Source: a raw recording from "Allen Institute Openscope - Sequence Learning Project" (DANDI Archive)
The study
Head-fixed mice on a running wheel passively watch three 2 s natural movie clips (A, B, C) while two-photon imaging covers several visual cortical areas and depths. It asks whether cortical neurons come to predict a learned A-B-C sequence, and whether this is common to several areas.

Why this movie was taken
It is one of many recordings, not chosen for what it shows. Random-order sessions with clips and grey screen were run before and after training; this one follows three training sessions. Awake male mouse 683238, 108 days old, Cux2-CreERT2;Camk2a-tTA;Ai93(TITL-GCaMP6f); posteromedial visual cortex (PM), 260 µm deep, 68 min into the session. GCaMP6f in upper-layer excitatory neurons brightens when a cell fires. Left: fluorescence. Right: same field as dF/F against each pixel's clip median, 0% (black) to +44% (white); flickering speckle is noise. 142 frames over 59.32 s, about 0.42 s apart, each averaging 4 raw frames; 1.17 µm pixels; motion-corrected, smoothed. Onsets (s): A 22.9, 54.9, 56.9; B 10.8, 12.9, 16.9, 28.9, 34.9, 46.9, 50.9; C -1.2, 4.8, 8.8, 20.9, 24.9, 30.9, 38.9, 48.9, 52.9, 58.9; grey otherwise. Running (3 s means): -1 to 5 cm/s until 33 s, then 0 to 1 or slightly negative.

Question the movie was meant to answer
Does fluorescence change anywhere in the field, when, and is any change related to clips, grey screen or running?

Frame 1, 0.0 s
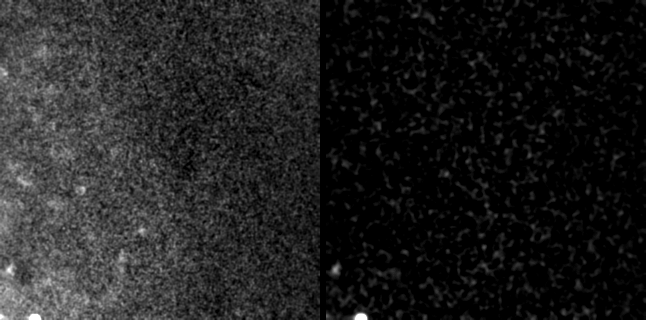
This is a living sheet of excitatory neurons in upper-layer PM, a higher visual area that receives much of its drive from primary visual cortex. When one of these cells fires, voltage-gated channels admit calcium, which binds GCaMP6f. The indicator brightens within tens to hundreds of milliseconds and fades over several hundred more, so each frame reports recent spiking rather than single spikes. In mouse visual cortex generally, firing in these layers is sparse, and it depends on the image and on arousal and running. The experiment asks whether training on A-B-C leaves predictive activity in such cells. Here the clips come in random order, so any response must be judged against clip identity, grey periods and running.

Clip C has been on for 1.2 s, and most of the population is quiet or firing too little to detect. One cell, cut by the field edge, is strongly active, with dF/F at the top of the scale, and a second one nearby is moderately raised. Elsewhere dF/F is only speckle, and a few somata with resting fluorescence show no clear rise. Much of the field has weak baseline signal, so modest activity there could be missed. One frame cannot show whether C drove the two active cells or whether their calcium is rising or falling.

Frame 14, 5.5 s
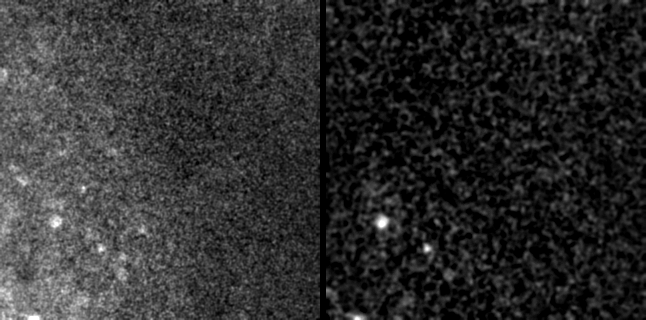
Activity passes among different, scattered neurons rather than rising across the sheet. The edge cell stays bright as C ends at 0.8 s, dims by 2.5 s in grey and is undetectable by 3.8 s, as expected when spiking slows and calcium is cleared. Its moderately raised neighbour also fades.

During grey, one cell is raised at 2.5 s, a second flares strongly by 3.4 s and stays bright at 3.8 s, and a third is moderate at 3.8 s. The strong one is already dimmer at 4.6 s, when another cell lights up near the field corner. With the screen grey, this is probably spontaneous or internally driven firing, though a late response to C's offset is possible.

C returns at 4.8 s. Two previously quiet cells are faintly raised at 5.0 s and bright by 5.5 s, and the edge cell is partly back, which makes it a candidate C cell; the tissue shifts by only about 1 µm, too little to mimic its return. The early neighbour stays dark. One repeat cannot establish tuning. Background dF/F also rises, by about as much where tissue signal is weak as where it is strong, so stray screen light is likelier than neuropil.

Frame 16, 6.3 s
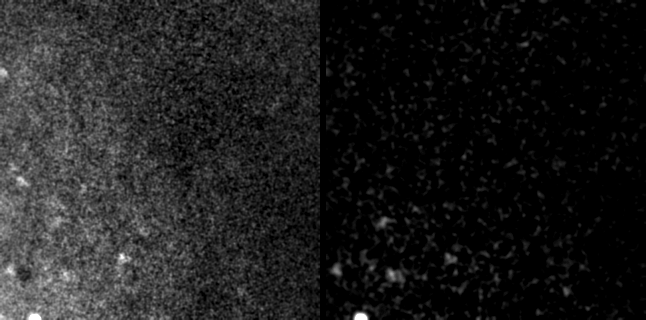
Firing shifts between cells while clip C is still on, so the population is not simply holding one response to it. The edge cell climbs from partial brightness to the top of the scale by 5.9 s and stays there at 6.3 s, 1.1 to 1.5 s into the clip. It was also bright 1.2 s into the previous C, so it looks more like a C cell, perhaps driven by a later part of the movie. Two repeats are few.

Its moderately raised neighbour of the first C also returns, weakly, at 5.9 and 6.3 s, so it too was active at the same phase of two Cs, though near the noise limit. The two cells lit early in C fall away: the smaller is lost by 5.9 s, and the larger dims stepwise to a faint trace, consistent with calcium clearing after a brief burst. Two more cells rise weakly by 6.3 s.

Background dF/F drops across the whole field, most clearly where tissue signal is weak, while the edge cell stays bright. Its earlier rise was therefore not a sustained neural response to C; the screen's changing light is the likeliest cause.

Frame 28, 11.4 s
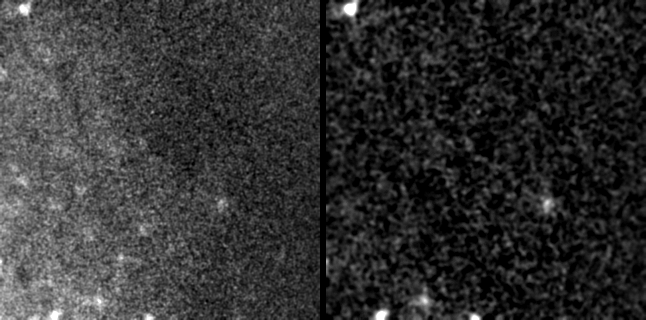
The edge cell repeats its C-linked pattern, strengthening the case for tuning. It declines after C ends at 6.8 s, is undetectable at 8.8 s, and is bright again by 9.7 s, 0.9 s into the third C. It is gone by 11.4 s, after B begins. Being dark at C's onset fits a drive from later content rather than anticipation.

Other cells follow different timing. One jumps from noise to the top of the scale at 6.7 s, in the last 0.1 s of C, stays bright at 7.2 s and dims by 8.0 s: a brief burst that began before C's offset, so late C content could have driven it. Another, at the side, is already bright at 8.4 s in grey and still at 8.8 s, so the C starting then did not drive it. From 9.7 to 10.5 s in C, two more border cells become strong. They stay bright after the edge cell has faded, so they are firing independently and tissue movement is not their cause. At 11.4 s, 0.6 s into B, a corner cell is strong and a distant one moderate: possible B responses, seen once.

Background dF/F peaks about 0.7 s into this C and falls below its grey level by 1.3 s, as in the previous C, which fits light from the screen.

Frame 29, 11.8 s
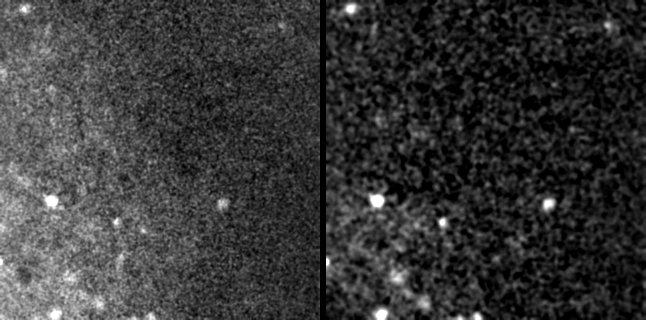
A new group of neurons fires about midway through clip B. Two cells indistinguishable from noise at 11.4 s are bright by 11.8 s: the larger reaches the top of the dF/F scale and a smaller one nearby is clearly raised. So steep a rise within one 0.42 s step suggests a short burst of spikes, with calcium entering much faster than it is cleared. The smaller profile may be a soma cut off-centre.

The distant cell that was moderate at 11.4 s brightens further, so it is still being driven, while the corner cell dims somewhat, suggesting its firing has slowed. Fainter rises appear in a diffuse patch low in the field and at the opposite upper corner, and a cell at the side border strengthens, though movement could contribute there.

These rises come 0.6 to 1.0 s after B's onset, probably too late for a simple onset response. Later content in B could drive them, but so could spontaneous firing or a change in arousal; the next B, at 12.9 s, offers a test.

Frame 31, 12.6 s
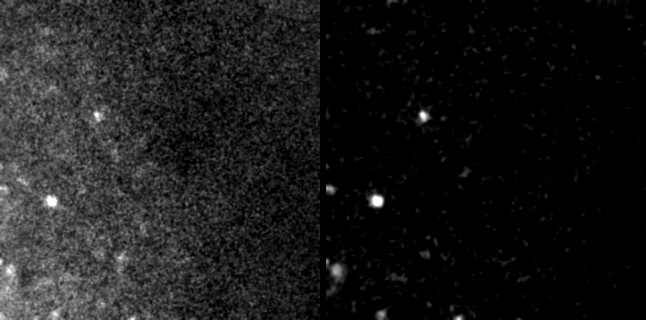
Late in clip B the active group breaks up: one neuron keeps firing while its companions fall silent and others take over. The large cell that flared at 11.8 s stays at the top of the dF/F scale through 12.6 s, which points to continued spiking, since GCaMP6f would otherwise be fading. The smaller cell beside it and the distant cell lose most of their signal by 12.2 s, so they probably fired only briefly; resting cells do not dim at that moment, so no shift of focus is needed to explain it. The corner cell dims too.

Near it, another cell flashes at 12.2 s and is gone by 12.6 s. A mid-field cell, faint at 12.2 s, becomes bright, and one or two profiles rise at the side border. This turnover could follow B's changing scenes or be spontaneous.

Background dF/F falls sharply about 0.2 s before B ends. It falls even where tissue signal is weak, so stray screen light is more likely than widespread silencing.

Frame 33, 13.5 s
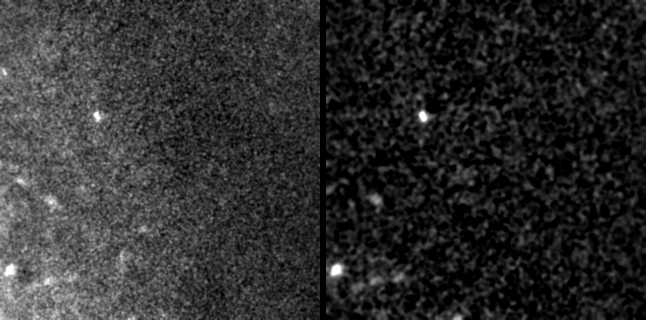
As one B clip gives way directly to another, firing passes from one strong neuron to a second, while a third carries on through the boundary. The large cell that peaked late in the first B falls from about 41% dF/F at 12.6 s to 25% at 13.0 s and 18% at 13.5 s, consistent with its burst ending and calcium being cleared, though not yet completely. A cell near the lower side border, only moderate at 12.6 s, reaches the top of the scale by 13.0 s and holds it. Its rise was under way before B restarted at 12.9 s, so late content of the first B or spontaneous firing is likelier than an onset response. The mid-field cell stays bright, suggesting continued spiking across the repeat.

At 13.5 s, 0.6 s into B, the large cell has not refired, but it was also quiet at this phase before, so its tuning remains untested.

Background dF/F rises again even where tissue signal is weak, which fits stray screen light better than widespread recruitment.

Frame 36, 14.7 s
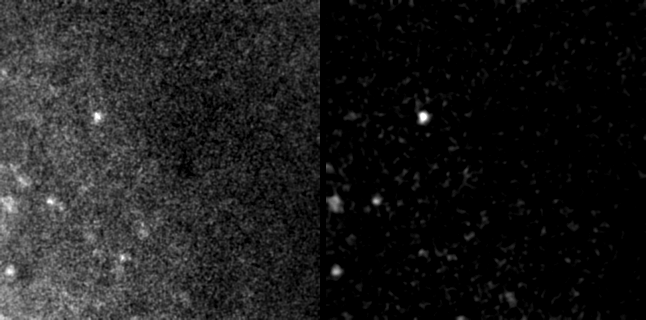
The second B does not replay the first at the level of single cells, which weakens the case for the large cell being a reliable B cell. It topped the scale 1.0 to 1.8 s into the first B, but over the matching phase here it keeps fading from that burst, to about 13% dF/F at 14.3 s, and recovers only to about 22% at 14.7 s. That small upturn, 1.8 s into B, could be a much weaker response or stray spikes.

Two other cells dominate. The mid-field cell stays bright for over 2 s, so it is probably still spiking. It was faint or undetected through most of the first B, so no single B scene explains it. The lower border cell fades from 13.9 s, consistent with slower firing and calcium clearance.

A low-lying cell is briefly raised at 13.9 s, and a border cell newly appears at 14.7 s despite the falling background; spontaneous firing or late B content could drive either.

Background dF/F drops 1.8 s into B, as before. That repeat suggests a B-locked change in screen light.

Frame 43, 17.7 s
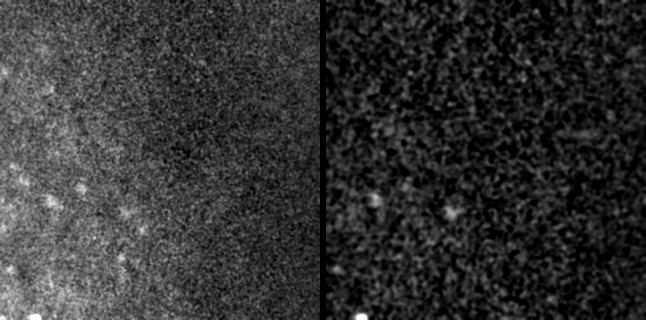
Through the grey gap most of the sheet goes quiet, leaving one slowly fading neuron until B returns. That cell, apparently the lower border cell seen earlier, is moderate at 14.7 s and tops the dF/F scale at 15.1 s, around B's offset at 14.9 s. Late B content, the offset or spontaneous firing could have driven it. It stays near the top to 16.0 s, then shrinks stepwise to a faint trace by 17.7 s. A decline this long for GCaMP6f suggests some continued spiking, or a very large calcium load. The mid-field cell also fades, reaching a trace by 16.0 s, so its sustained firing has ended.

B restarts at 16.9 s. The edge cell of the three earlier Cs, undetected at 16.8 s, is bright by 17.2 s and stays so. Firing 0.3 s into a B shows that it is not exclusive to C, and the timing is earlier than in any C so far. By 17.7 s two other cells rise moderately; one of them is the large cell, beginning to refire 0.8 s into B, near the phase of its first burst. Background dF/F climbs too, at nearly the same phase as in the previous B, supporting a B-locked screen-light contribution.

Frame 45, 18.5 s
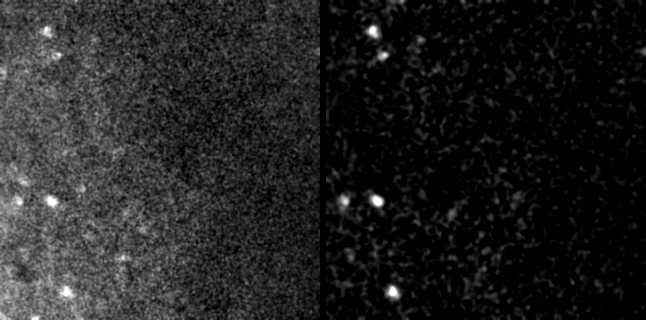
Midway through the third B, two neurons refire at phases matching the first B, within a group that builds at staggered times. The large cell, moderate at 17.7 s, tops the dF/F scale at 18.1 and 18.5 s, 1.2 to 1.6 s into the clip; in the first B it did so at 1.0 to 1.8 s. An upper cell climbs from faint to strong by 18.5 s, 1.6 s into B; it flashed 1.4 s into the first B. Both stayed off, or nearly so, at this phase of the second B, so the match is suggestive rather than reliable. That silence could reflect adaptation to an immediate repeat, or chance.

A lower cell joins from noise at 18.1 s and stays bright, pointing to continued spiking or a large calcium load. Another companion sharpens at 18.1 s, then falls to a trace, a briefer burst. The edge cell lit near B's onset fades away. By 18.5 s a neighbour of the upper cell and a side-border cell newly appear; the latter also fired around 8.8 s, from grey into C.

Background dF/F drops again, 1.6 s into B, a third near-matching drop that favours screen light. The cells brighten against that fall, so it cannot explain them.

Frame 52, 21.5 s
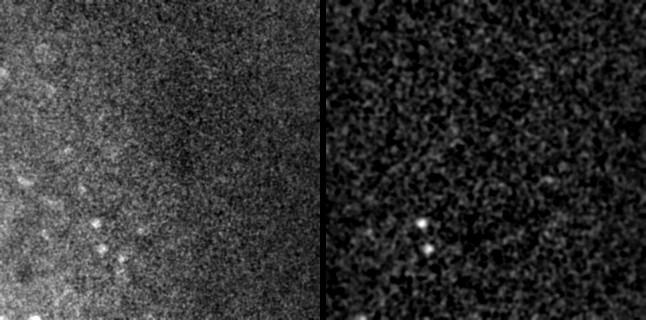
The B-associated group falls silent, a different neuron bursts during grey, and C's return finds another pair active. By 18.9 s, B's offset, the upper and side-border cells are almost lost and their companions dimmer; by 19.4 s only one faint trace, the large cell, remains. Calcium clearance after firing stops explains this, since resting cells keep their brightness.

By 19.8 s, 0.9 s into grey, one cell jumps from noise to the top of the dF/F scale. It is still there at 20.2 s, when another is weakly raised, and fades by 21.0 s: probably spontaneous firing, though a delayed offset effect is possible. With random order, it is poor evidence of anticipating C.

C starts at 20.9 s. Two neighbouring neurons, undetected at 21.0 s, are bright by 21.5 s. One of them also fired 0.7 s into the 4.8 s C, so it is a candidate early-C responder, although it was silent at this phase of the 8.8 s C. The edge cell is only moderately raised at 21.5 s, earlier and weaker than in previous Cs. Background rises as at this phase of the 4.8 s C, consistent with C-locked screen light.

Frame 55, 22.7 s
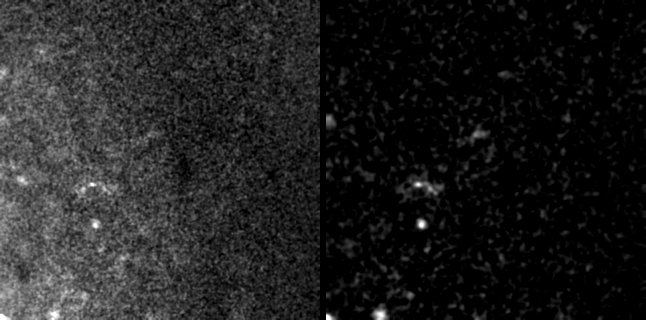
Through the second half of C, one neuron keeps firing while others join only briefly, and a process-like structure lights up near C's end. Of the early pair, one cell climbs to the top of the dF/F scale at 21.9 and 22.3 s, then dims, suggesting spiking that lasted about a second. Its partner is mostly gone by 21.9 s, a shorter burst. A cell farther up flashes at 21.9 s and fades within a frame. The edge cell is silent after its weak rise at 21.5 s, its poorest C response so far.

At 22.3 s, 1.4 s into C, two lower-edge cells and a corner profile become strong; one of the edge cells is nearly lost by 22.7 s. These two edge cells are the border pair that also joined late in the 8.8 s C, so later clip content may drive them.

The profile at 22.7 s is elongated and irregular, about 35 µm long, so it is probably a calcium-filled dendrite lying in the plane, perhaps of a cell outside it. Resting cells stay equally sharp, so it did not simply drift into focus.

Background dF/F drops by 22.3 s, near the phase of the fall during the 4.8 s C, supporting C-locked screen light.

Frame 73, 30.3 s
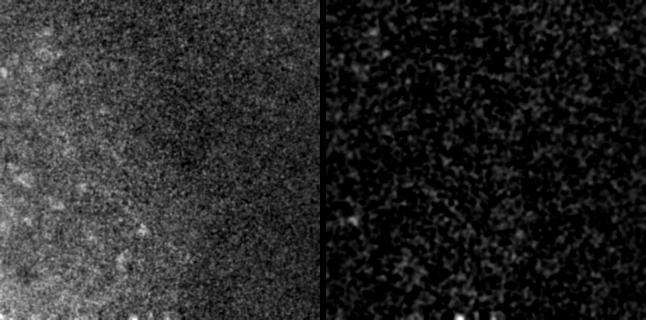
Across A, C, grey and B, firing keeps moving between small sets of neurons, but the edge cell again marks C. The curved process stays lit through 23.6 s, 0.7 s into A, then fades, so its activity is not confined to C. A distant cell on the dim side and a cell near the process peak at 23.6 s, and at 24.4 s another neuron tops the scale, so A recruits several cells in turn.

C returns at 24.9 s. Several left-side cells are raised at 25.2 s, but most were already raised late in A, so C did not start them. The edge cell is faint to moderate at 25.2 s, tops the scale at 26.1 and 26.5 s, 1.2 to 1.6 s into C, and fades in grey by 27.3 s: the same phase as in earlier Cs. The process is only weakly raised at 26.5 s.

In grey two upper cells flare by 27.8 s. A lower cell, at noise at 28.6 s, is bright 0.1 s into B, too soon for a B response, so spontaneous firing is likelier; random order makes prediction a weak explanation. At 30.3 s, 1.4 s into B, a lower-edge profile is strong. It was also bright mid-way through the 10.8 s B, a partial repeat, but it was silent in the 16.9 s B. The large cell stays silent.

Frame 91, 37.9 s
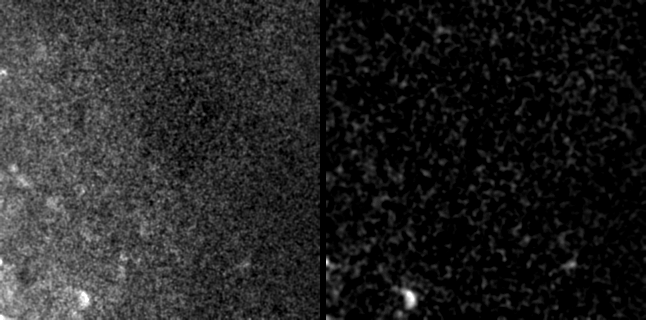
Firing stays sparse, and the edge cell again follows C. The curved process relights at 30.7 s, 1.8 s into B, and stays raised to 31.6 s in C, so it crosses clip boundaries. One neuron, which also fired in grey near 27.8 s, jumps from noise to the top of the dF/F scale by 31.1 s, 0.2 s into C, holds to 32.0 s and is lost by 32.8 s; so early a rise probably began before C could act. The edge cell tops the scale at 32.0 and 32.4 s, 1.1 to 1.5 s into C. With it rise a border cell and a corner profile that were also strong late in the 20.9 s C. The corner profile stays bright to 34.5 s in grey, so its activity outlasts the clip.

In the next B a border profile flashes at 35.8 s and a small cell follows at 36.2 s, without the large cell. As grey returns, a distant cell and a side-border profile are bright at 37.0 s, and a crescent-shaped profile, perhaps cytoplasm beside a GCaMP-poor nucleus, peaks at 37.9 s. Running averages 0 cm/s from 33 to 36 s but 2 cm/s from 36 to 39 s, so these bursts are not clearly from a still animal; a single coincidence cannot show that movement caused them.

Background dF/F again rises early and falls late in both clips, supporting stimulus-locked screen light.

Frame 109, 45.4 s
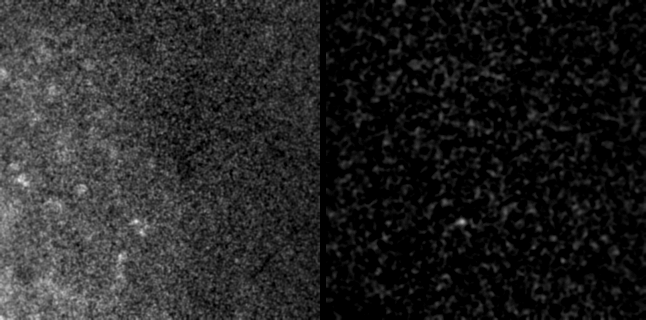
The population settles into its quietest stretch so far, during the longest grey gap yet. The crescent-shaped cell fades to a trace by 39.1 s, consistent with its burst ending and calcium being cleared, and no new cell stands out 0.2 s into C. The edge cell then rises at 40.0 s, 1.1 s into C, and is almost gone by 40.4 s: a short, weaker response, but at its usual phase, and almost the only clear one in this clip.

In grey, 41.2 to 45.0 s shows no more than faint patches near the noise limit, in every frame. One small mid-field profile, probably part of a soma, then rises moderately by 45.4 s. With 4.5 s of grey behind it, a delayed C response is unlikely, so spontaneous firing is the better guess.

Running averages 0 cm/s from 39 to 45 s, and both the blank screen and the stillness could lower drive to these cells; this stretch cannot separate them. Background dF/F again falls late in C and recovers in grey, fitting screen light.

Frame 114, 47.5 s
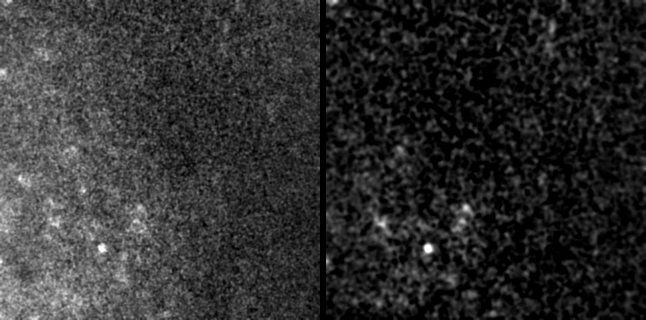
The quiet spell ends before any clip appears, so this first burst is not a response to B. Near the end of the grey gap, a lower cell rises faintly at 45.9 s, tops the dF/F scale at 46.3 and 46.7 s, then fades to a trace by 47.5 s. It is the same cell that flared at 3.4 to 3.8 s, also in grey, so it probably fires without any clip. With random order, anticipation of B is a weak explanation.

As B starts at 46.9 s, firing passes to other neurons. A compact nearby profile, faint at 46.7 s, is bright at 47.1 s and at the top of the scale by 47.5 s, and a cell to its left strengthens. These are the two cells that fired together early in the 4.8 s C, so neither is specific to C. A pair of mid-field profiles, one where the 45.4 s rise was, also strengthens. The faint early rises suggest some firing began before B. With the mouse nearly still, running is not needed for this recruitment.

Background dF/F also rises at 46.3 s in grey, about twice as much where tissue signal is strong as where it is weak. Clip-linked rises are more nearly uniform, so this one is better explained by diffuse neuropil calcium than by the screen.

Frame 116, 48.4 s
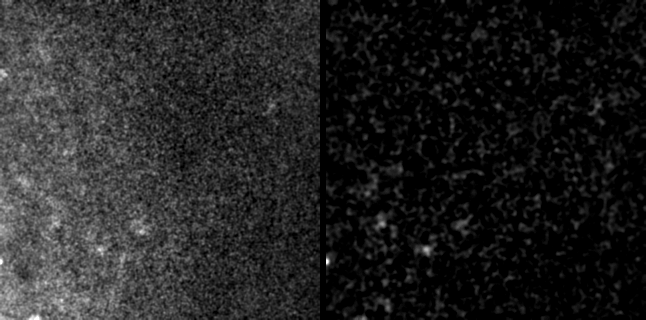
Midway through clip B, firing pauses in one neuron and shifts among its neighbours. The compact cell falls from about 42% dF/F at 47.5 s to 11% at 48.0 s and partly recovers to 18% at 48.4 s, while the cell to its left dips only slightly, from 17% to 12% and 14%. Other isolated cells here lost as much in one 0.42 s step when they stopped firing, such as the distant cell in the first B, so a brief pause in spiking followed by a weaker burst explains the compact cell. Resting cells keep their brightness at 48.0 s, which argues against the tissue moving out of focus.

Of the mid-field pair, the lower profile brightens at 48.0 s and fades by 48.4 s, a short burst. A side-border cell rises to the top of the scale and holds. It has been faintly raised since 45.9 s, in grey, and was bright in an earlier grey period too, so this is not simply a B response.

The large cell is silent throughout, although this is the phase at which it peaked in the first and third B. Background dF/F falls 1.5 s into B, as in earlier Bs.

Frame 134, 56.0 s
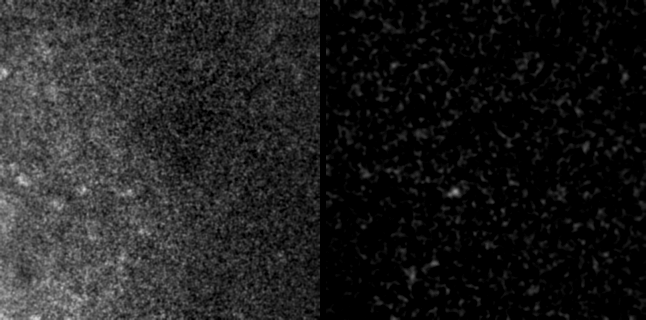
The edge cell fires in both C clips of this C-B-C-A run, the clearest stimulus link here. It is bright by 49.6 s, 0.7 s into C, and saturates from 50.1 s until 51.7 s, outlasting C by about 0.8 s. It fades to noise by 53.0 s, at the end of B, and returns to the top of the scale at 53.8 and 54.3 s, 0.9 to 1.4 s into the next C. Its signal in B is therefore the slow end of one C response, not a response to B.

The cell left of the compact one was already rising at 48.8 s, before C; it and an upper cell are bright at 49.6 s and lost by 50.9 s. A left-side cell is strong at 50.1 and 50.5 s, late in the first C only. A small lower profile is weakly raised as the first C ends and again from 54.7 to 55.1 s, but it runs on into A and stays near the noise limit.

A faint mid-field cell appears at 53.4 s and remains 1.1 s into A, so no single clip explains it. The distant cell that fired at 23.6 s, 0.7 s into the first A, rises again at 55.5 s, 0.6 s into this one, which makes it a weak candidate A cell. Background dF/F is again low late in both Cs.

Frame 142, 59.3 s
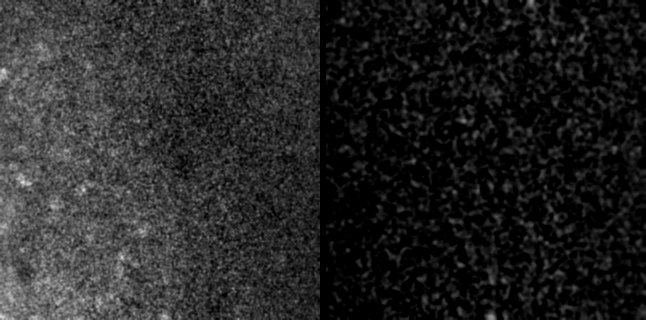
Several neurons fire early in the second of two back-to-back A clips. Near the end of the first A only the mid-field cell is raised. By 57.2 s, 0.3 s into the repeat, a left-side cell that also fired late in the 48.9 s C is bright, two lower-edge profiles are strong, and the distant cell of the two earlier As is moderate again. It has now risen early in all three As and at no other clear time, but weakly and with different delays. The left cell falls to a trace by 57.6 s, a brief burst, while the lower pair strengthens and another distant cell appears. One lower cell stays at the top of the scale at 58.1 s, but at the matching phase of the first A it was not raised, so A alone does not explain it. Nearly all are silent by A's offset, and 0.4 s into C only one of the lower-edge profiles remains; the edge cell has not yet had time to respond.

Overall, fluorescence does change, as brief bursts in scattered cells during clips and grey, and while running or nearly still. One edge cell rose in every C that was followed to mid-clip, nine in all, and independently in only one B, so its link to C is strong. Other links rest on too few repeats, and prediction is unproven.

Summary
Upper-layer excitatory neurons in PM admit calcium when they spike, and GCaMP6f brightens and then fades as calcium is cleared. Over 59 s, small and changing sets of cells fired brief bursts; the sheet never responded as a whole. The clearest pattern belongs to one cell cut by the lower field edge. It rose in all nine C clips that were followed to mid-clip, usually peaking 0.9 to 1.6 s after onset (6.3, 9.7–10.1, 26.1, 32.0 and 53.8 s), but weakly at 21.5 and 40.0 s. It often stayed bright after C, into grey or B, and fired independently in one B (17.2 s). One large cell peaked at a similar phase of the first and third B (11.8–12.6 and 18.1–18.5 s), and an upper cell did so too (12.2 and 18.5 s). A weak distant cell rose early in all three As (23.6, 55.5 and 57.2 s). Other cells burst in grey, as at 3.8, 20.2 and 46.3 s; the cell of 3.8 s is the one that fired at 46.3 s. The quietest stretch was 41.2–45.0 s, in grey.

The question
The movie answers this largely for clips and poorly for running. Fluorescence clearly changes in scattered cells: compare 12.6 and 18.5 s with the nearly silent 42 to 45 s. The edge cell is linked to C: nine of nine Cs, against one of seven Bs once carry-over from C is set aside, a difference far beyond chance. The two B-linked cells were active in at most three of seven Bs and the A-linked cell had only three chances, so those links are suggestive. Bursts in grey show that clips are not required. Running was slow, averaged 0 cm/s at 33–36 s, 2 cm/s at 36–39 s and about 0 afterwards. Cells still fired when the mouse was nearly still (46.3, 50.1 and 57.2 s), so running is not required, but the quietest stretch combined stillness with grey and its effect is unresolved. A field-wide rise and fall follows each clip's own time course, is present where tissue signal is weak, and recurs in another recording of the same site, so it is probably screen light. Residual tissue movement is about 1 µm and no focus shift was found that explains the bursts. Prediction is not shown.

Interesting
1. The edge cell responds late in C rather than at its onset, so it probably follows particular content of that movie. Its size varies from barely raised to saturated. I am confident of the link to C, less of what in C drives it. Tracking the whole soma, with many repeats, pupil size and shuffled frames of C, would show whether content, sequence or arousal sets the response.

2. The large cell and the upper cell fired in the first and third B but not clearly in the B that immediately followed the first, nor in the four later Bs. This could be adaptation to repetition plus a change of state, or chance. Confidence is low. Many B-B and B-grey-B pairs would test it.

3. An elongated profile, about 35 µm long, lit up across clip boundaries: from late C into A (22.7–23.6 s) and from late B into C (30.7–31.6 s), with a weak rise at 26.5 s. It could be a dendrite carrying back-propagating spikes or local calcium events. I am moderately sure it is a process; its timing argues against tuning to one clip. Fast multi-plane imaging of sparsely labelled cells would connect it to a soma.

